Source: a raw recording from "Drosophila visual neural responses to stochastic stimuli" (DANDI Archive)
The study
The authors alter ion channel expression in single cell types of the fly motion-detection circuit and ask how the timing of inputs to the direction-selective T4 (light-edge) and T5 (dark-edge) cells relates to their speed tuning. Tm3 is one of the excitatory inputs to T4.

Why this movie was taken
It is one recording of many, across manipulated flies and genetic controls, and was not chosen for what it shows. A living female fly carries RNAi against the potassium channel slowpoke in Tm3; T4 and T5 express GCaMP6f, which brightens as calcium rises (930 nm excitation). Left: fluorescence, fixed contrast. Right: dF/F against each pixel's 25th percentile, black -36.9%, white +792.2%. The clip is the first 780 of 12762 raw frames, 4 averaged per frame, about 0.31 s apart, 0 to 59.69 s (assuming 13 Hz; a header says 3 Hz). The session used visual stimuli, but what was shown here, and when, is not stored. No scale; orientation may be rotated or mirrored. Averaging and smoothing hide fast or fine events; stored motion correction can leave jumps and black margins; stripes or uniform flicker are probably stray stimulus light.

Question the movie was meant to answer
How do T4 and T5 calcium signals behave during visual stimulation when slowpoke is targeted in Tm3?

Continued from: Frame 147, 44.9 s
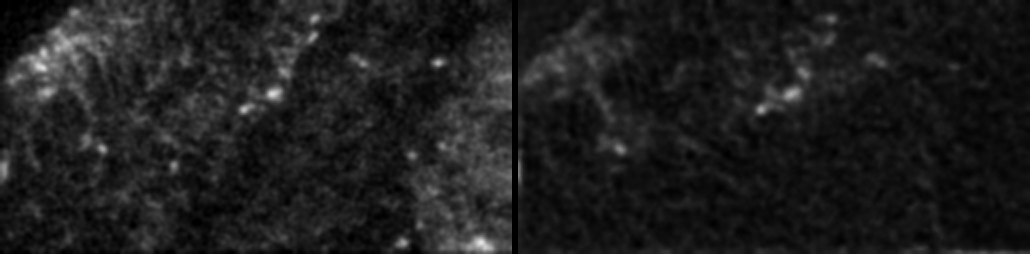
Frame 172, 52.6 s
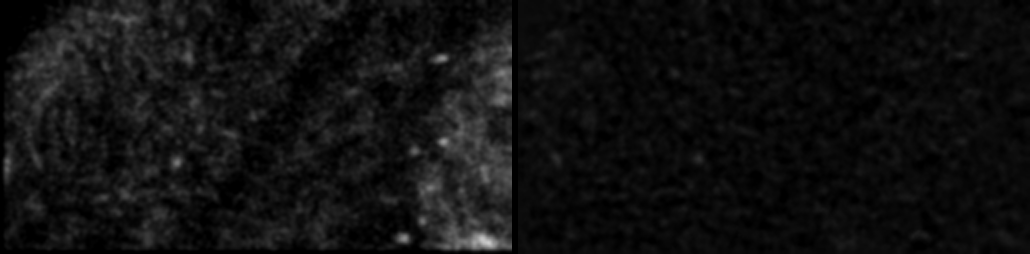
The T4/T5 population finishes its inward response, rests, and then responds again at the outer margin. The first path is strongest at 45.2 s. At 45.5 s an oblique chain of puncta nearer the denser tissue lights up, stays strong at 45.8 s and is near baseline by about 46.8 s, while the first path has faded by 46.2 s. The small spot I noted at 44.9 s sits near this chain's upper end, so it probably was the start of the second band. An edge crossing retinotopic columns fits, but here the second band follows and outlasts the first, and drive was probably brief.

Outer-margin neurites are near rest by 46.2 s, then rise from about 48.6 s, peak near 49.8 s and fade by 52.3 s. The inner swelling returns with them at nearly its 44.9 s strength, and a short process near the upper edge peaks at 49.5 s. The rise is about three-quarters as strong as at 44.9 s. The landmarks and denser tissue do not change with it, so renewed calcium entry is more likely than a depth shift. Stray light has just reached its low level, so these may be columns reached last by the dark edge, or cells responding after it has passed.

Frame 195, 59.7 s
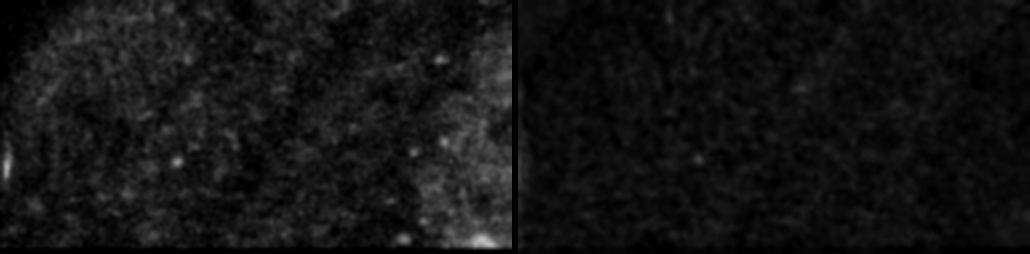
The T4/T5 population stays close to rest to the end of the clip, with no new wave along either band. One small swelling in the outer part of the dimmer neuropil rises briefly and weakly at 55.4-56.0 s and is gone by 56.6 s. At 56.9-57.2 s a forked process at the outer margin and a short process near the upper edge rise modestly in both fluorescence and dF/F, and both are near baseline by 58.5 s. They are local, without a broad haze, and the upper process is not the one that peaked at 49.5 s, so brief, weak drive is more plausible than a depth shift. They coincide with the start of a new, gradual rise in stray light from about 57 s, so another light edge is probably entering; if so, it has not yet strongly driven the imaged columns.

Across the minute, long quiet periods separate brief, local responses. The large inward and outward sweeps came while stray light was rising, and the outer-margin responses while it was falling or just after, as T4 and T5 driven by light and dark edges would predict. Without exact stimulus timing and matched controls, slowpoke knockdown in Tm3 cannot be linked to their speed, size or decay.

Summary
T4 and T5 neurons compute motion direction by comparing inputs from neighbouring points in visual space, Tm3 being one exciter of T4. Effective motion raises their calcium, which GCaMP6f reports. Here the population was mostly at rest, with brief, local responses.

From 12.6 s a cluster of neurites became active; by 13.8-14.2 s activity was advancing along two bands in parallel, then decayed unevenly from about 14.5 s. A cluster at the lower limit of view was weakly active from about 20.5 to 29 s, and from 25.2 s a tuft, a swelling and a Y-shaped neurite at the outer margin responded, the swelling lasting until about 30.8 s. At 32.0-34.5 s activity swept inward along two bands, opposite to the earlier advance, ending in a strong response at their deep end at 34.2 s, and cleared by about 35 s. A shorter inward response ran from 44.6 s to about 47 s with the same outer-margin tuft, which responded again at 48.6-52 s; weak rises followed at about 57 s.

Stray light around the tissue rises gradually at about 9-16, 32-37 and after 57 s and falls at 21-26 and 44-49 s, with closely similar timing in five other recordings. This fits alternating light and dark edges crossing the screen, but the edges themselves are inferred. Tissue movement could alter some intensities.

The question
The movie answers partly. In this slowpoke-RNAi fly, T4/T5 neurites can still produce large, local calcium responses that advance in order: 14.2 s shows both bands active, and 33.8 s shows activity deep along the inward path with earlier neurites cleared. These two sweeps came while stray light rose, so they are probably mainly T4. The 25.5 and 44.9 s frames show an outer-margin group active while it fell, probably T5. Steady bright or dark periods drove little; 0 and 59.7 s show rest.

It does not show how these signals depend on slowpoke. Stimulus direction, speed and exact timing are missing, and T4 and T5 share one indicator. Control flies show brief responses in the same time windows, but different imaged regions and brightness prevent comparison of size or decay. Duration estimates also assume 13 Hz; at 3 Hz every response would be over four times slower.

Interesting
1. Two bands advance together, one way at 13.5-14.2 s and the other at 32.3-34.5 s, and the second pair runs largely beside the first. Opposite light edges may drive differently tuned T4 subtypes in separate strips or lobula plate layers. Parallel advance is fairly certain, its cause is not. Test with edges in known directions, anatomical registration and subtype-specific drivers.

2. Decay can differ in one place: the same beaded chain takes about a second to halve after 14 s but about 0.3 s after 32.9 s. Longer drive in the first sweep explains this better than local calcium handling. Confidence is moderate, since peaks reach the display limit, neurites may overlap and depth changes distort decay. Test with repeated identical stimuli, a structural red label and voltage imaging.

3. Several rounded, ring-like units in the denser tissue light up one after another: in one order at 12.9-14.8 s, and with the last responder leading at 32.3-34.2 s. They are probably T4/T5 cell bodies, which lie in the cortex behind the lobula plate (PMC6338461), each following its own column. The sequences are fairly certain, the identity is likely. Test with a nuclear marker and z-stack, then trial-by-trial correlation with the bands.

